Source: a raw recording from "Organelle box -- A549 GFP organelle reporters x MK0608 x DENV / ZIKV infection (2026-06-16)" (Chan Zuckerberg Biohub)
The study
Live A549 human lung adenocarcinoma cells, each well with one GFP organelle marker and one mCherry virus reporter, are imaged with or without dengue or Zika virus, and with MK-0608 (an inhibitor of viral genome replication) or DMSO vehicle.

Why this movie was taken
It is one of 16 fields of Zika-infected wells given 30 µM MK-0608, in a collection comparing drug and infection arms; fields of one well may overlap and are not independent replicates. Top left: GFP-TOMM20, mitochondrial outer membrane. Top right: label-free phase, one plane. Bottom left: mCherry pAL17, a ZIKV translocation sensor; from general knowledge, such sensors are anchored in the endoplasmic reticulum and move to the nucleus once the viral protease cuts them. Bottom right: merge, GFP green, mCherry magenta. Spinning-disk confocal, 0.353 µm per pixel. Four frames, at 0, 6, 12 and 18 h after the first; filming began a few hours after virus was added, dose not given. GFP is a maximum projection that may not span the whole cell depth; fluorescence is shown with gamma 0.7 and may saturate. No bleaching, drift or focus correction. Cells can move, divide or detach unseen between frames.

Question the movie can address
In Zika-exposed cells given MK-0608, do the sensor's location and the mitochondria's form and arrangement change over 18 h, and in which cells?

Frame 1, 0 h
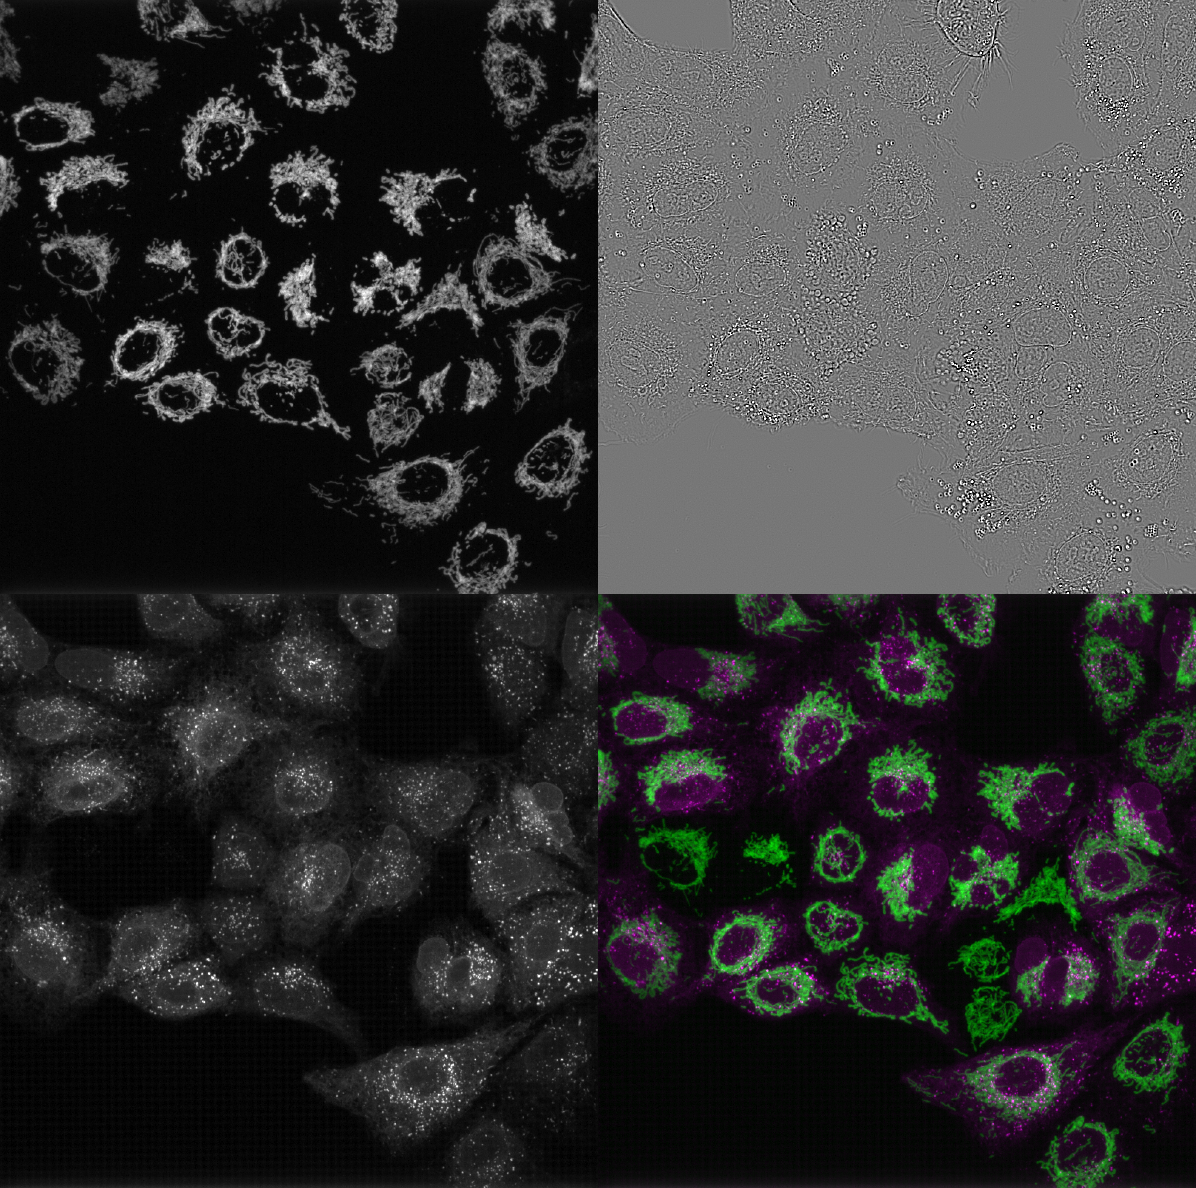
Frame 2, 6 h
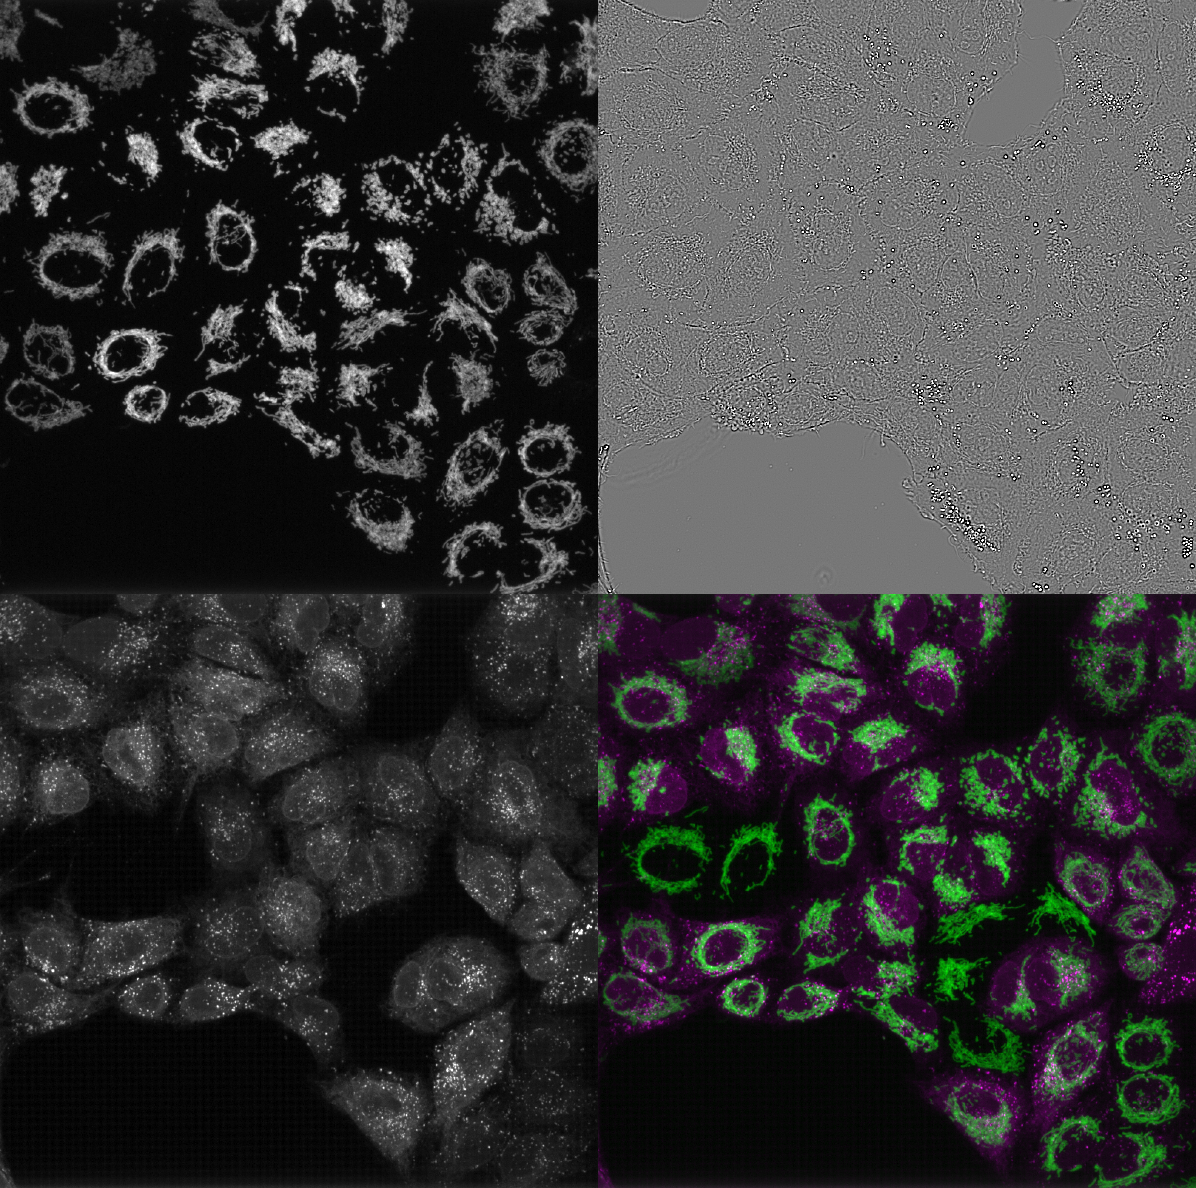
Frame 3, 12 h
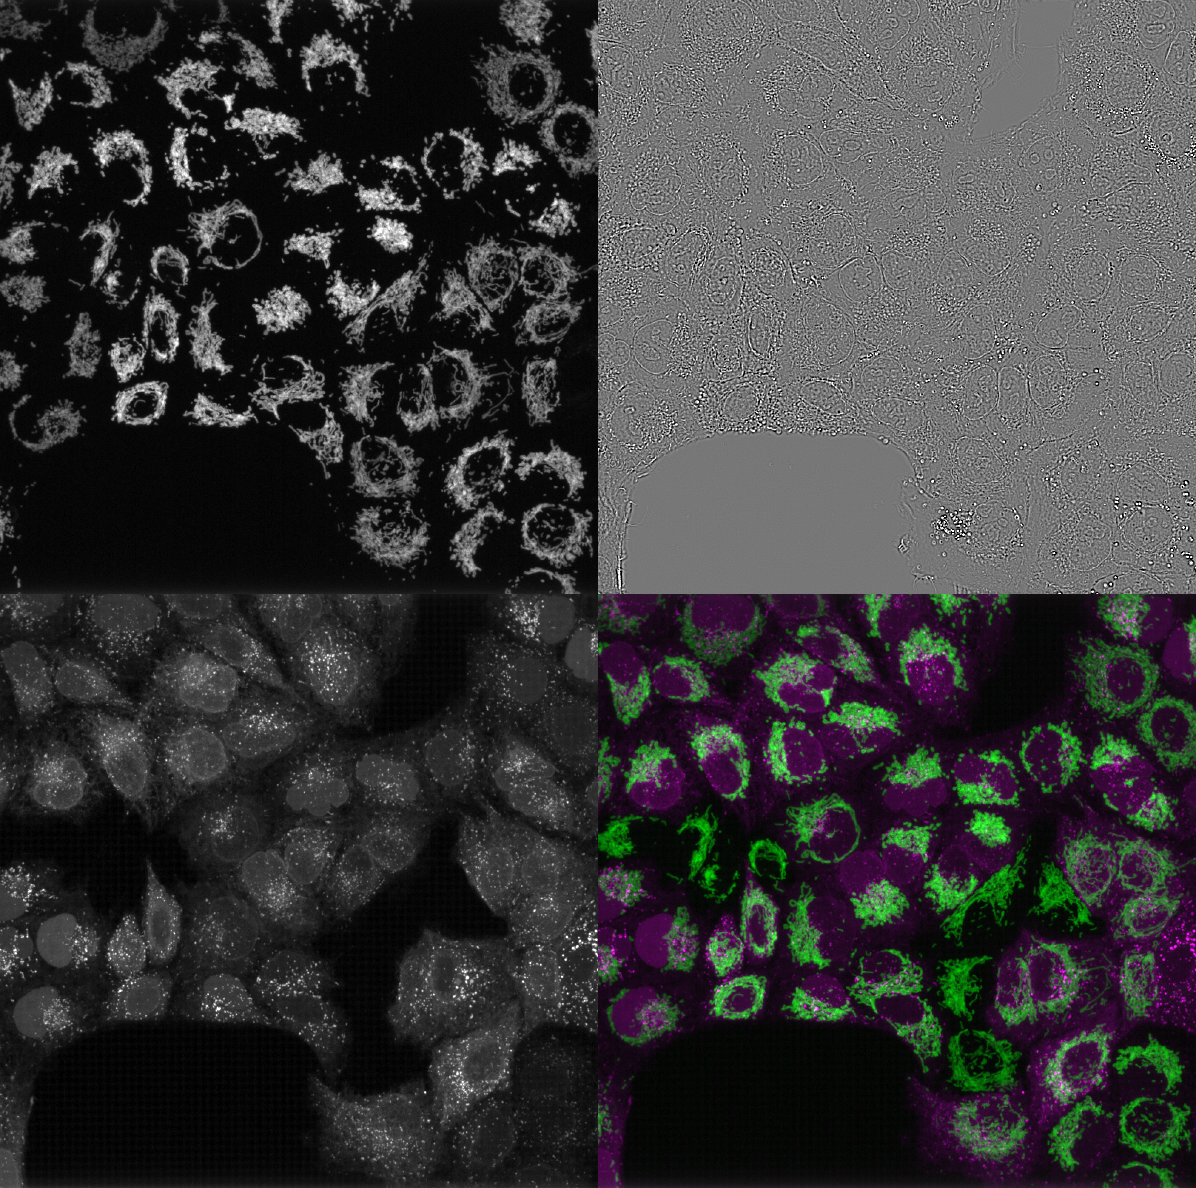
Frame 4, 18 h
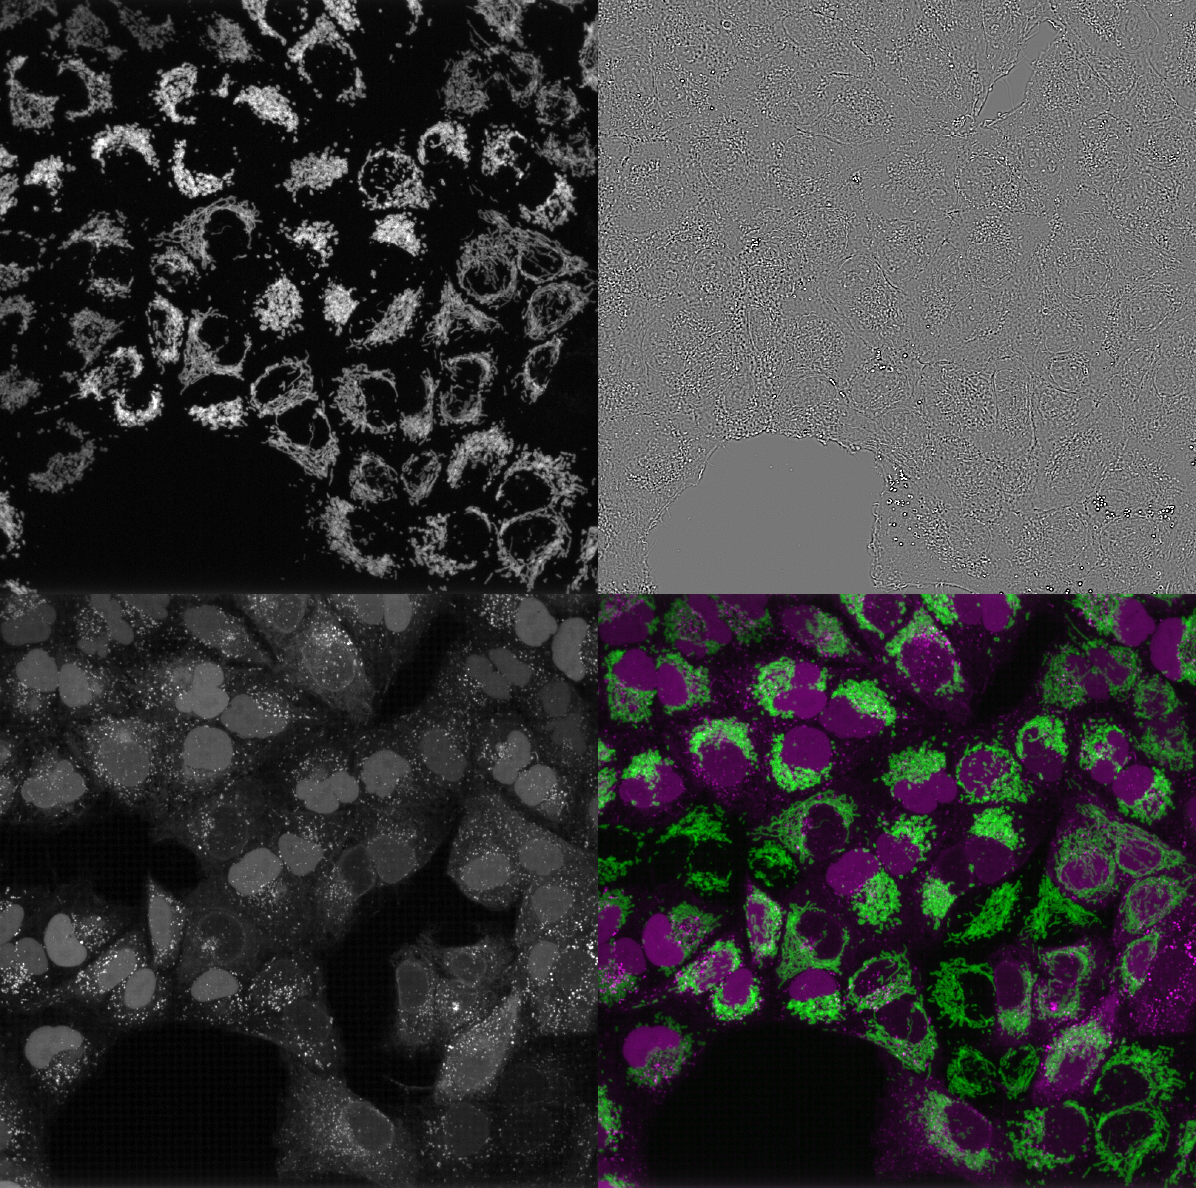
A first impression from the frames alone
Sensor enters nuclei late and in patches despite MK-0608. Seen: nuclei are mostly no brighter than cytoplasm at 0 and 6 h, a few are filled at 12 h, and many are filled at 18 h, while several right-hand cells gain little. Established: the sensor should be released by viral protease, and MK-0608 should block genome copying. Inference: protease crosses a threshold late, either from replication that escapes the drug or from genomes copied before it acted. The patchiness could reflect which cells received virus early, related cells, local spread, or differences in converting the nucleoside to its active triphosphate. That last option is untested here and would make drug escape a property of the cell. According to the notes, vehicle-treated infected wells fill earlier and uninfected wells show no such rise.

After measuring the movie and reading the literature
Zika sensor fills fewer nuclei, later, with MK-0608
In one well of Zika-exposed cells given a drug meant to block copying of the virus genome, a virus-protease sensor had still filled 81 of 185 counted nuclei by 18 hours, against 86 of 110 in an untreated infected well, and the uneven spread over the sheet was seen without the drug too.

Not tested: there is one well per arm, no viral RNA or NS3 stain, no uncleavable sensor, and no film after 18 h. Cause and mechanism are inferences.

Seen: in Zika-exposed A549 cells given 30 uM MK-0608, the sensor's haze fades and nuclei become smooth and evenly bright. In the main field 11 of 46 sensor-positive nuclei are filled at 12 h and 28 of 52 at 18 h; 12 h counts range from 7 to 17 with threshold. An automatic detector finds 0 and 1 filled objects at 0 and 6 h.

Across three drug fields, 23 of 145 nuclei are filled at 12 h and 81 of 185 at 18 h. Two vehicle fields give 52 of 91 and 86 of 110. The uninfected field with drug gives 1 of 38. Filling therefore goes with virus and is lower in the drug well at both times. The drug fraction at 18 h is still below vehicle at 12 h (44% against 57%), so a simple delay of one frame is not shown: a longer delay, fewer infected cells, or both remain open. Virus dose or density could differ between wells.

Filling under this drug is not by itself surprising. In Vero cells its EC50 is 1.3-20 uM and 22 uM left measurable viral RNA. Against that, 11 uM nearly abolished viral antigen in Vero, so late dosing, heavy infection or weaker action in A549 may contribute; the record gives neither dose nor timing. Translation of incoming genomes alone is less likely: in a yellow fever reporter it plateaus by 7 h, whereas filling rises between 12 and 18 h.

The spatial claim is weaker. Filling is similar left and right (15/25, 13/27), and 7 of the 8 sensor-poor cells lie in the right half. Binary clustering is not significant in the main field (p=0.14) or in vehicle field C5_4 (p=0.12), but is in two drug fields and in vehicle field C5_12. The graded ratio clusters in all five. Clustering is thus not specific to the drug, and gives no support to cell-specific activation of the nucleoside. Related cells and infection timing were not tested.

Projection haze could hide weak filling and shift counts; it would not explain 1 of 38 in the uninfected field.

The nearest paper opened is PMC5850402, a Zika cleavage sensor entering nuclei of live A549 cells from 8-9.5 h. What is left as new is timing under MK-0608, from one well. Replicate wells with varied dose and addition time, filmed beyond 30 h with NS3 and RNA staining, would separate delay from a lower final fraction.

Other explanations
1. Well difference in virus dose or cell density with little drug effect (about 20%). For: one well per arm; sensor-covered area at 18 h is larger in drug fields (0.71-0.81 against 0.54-0.55), so virus per cell may differ. Against: all three drug fields lie below both vehicle fields at both times, which shows within-well consistency only. The area gap may itself result from infection damage.
2. Translation of incoming genomes without replication (about 7%). For: a replication-defective yellow fever reporter gives signal that lasts 24 h. Against: it plateaus by 7 h, while filling climbs between 12 and 18 h. Slow build-up of cut sensor is not excluded.
3. Cell-to-cell difference in nucleoside activation (about 5%). Against: clustering in vehicle is as strong; no drug-specific pattern. Not excluded.
4. Nuclear entry without cleavage, by toxicity, division or virus-induced leak (about 3%). Against: 1/38 in uninfected + drug. Leak caused by virus needs an uncleavable sensor.
5. Patchiness from missing sensor: 8 of 60 cells in D5_0 and 6 of 65 in D5_14, but 24 of 52 sensor-positive D5_0 nuclei also stay below the fill threshold.
6. Projection, averaging or display: the mCherry panel's projection is not stated. Cytoplasmic haze above or below a nucleus could hide weak filling or shift a ratio across the threshold. It is unlikely to create filling, since the same processing gives 1/38 uninfected. Gamma was undone, and contrast is fixed across movies.

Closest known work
Nearest: PMC5850402 (opened): ZIKV-NLS-GFP sensor in A549; live nuclear translocation from 8-9.5 h after infection, absent in mock, in step with NS3; proposes antiviral screening. Same cell type, virus and principle; no polymerase inhibitor found in the passages read.
PMC4862633 (opened): 7DMA (MK-0608) against Zika in Vero; partial RNA reduction at 22 uM, addition can be delayed to about 10 h. Same drug and virus; population endpoints, other cell line.
PMC9640912 (opened): FlavER ER-anchored sensor; dengue translocation from about 8 h, not in mock; Zika protease also cuts it. No drug experiment in the passages read.
PMC7157815 (opened): yellow fever entry reporter for translation of incoming genomes; bears on rival 2.
PMC10627821 (abstract only): heterogeneity in replication rates, another virus. PMC12336820 (abstract only): protease-activity reporter.
Left as new: only the per-nucleus timing of such a sensor under MK-0608 in A549, from one well per arm.

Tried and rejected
First detector, without a mitochondria-exclusion rule, gave as many hits in uninfected as infected fields; discarded. Earlier reading of 'a delay of one frame with counts drawing level at 18 h' rejected: it rested on object counts not divided by cell number; fractions are 44% against 78%. Left-right contrast rejected. Drug-specific patchiness unsupported. Detector areas not used, as outlines merge or include halo. Near-equality of integrated nuclear signal (drug 18 h 1.4-2.5 million, vehicle 12 h 1.8-1.9 million) is not used as evidence, because it also depends on cell number. No cell tracking: 6 h gaps make lineage links unsafe.

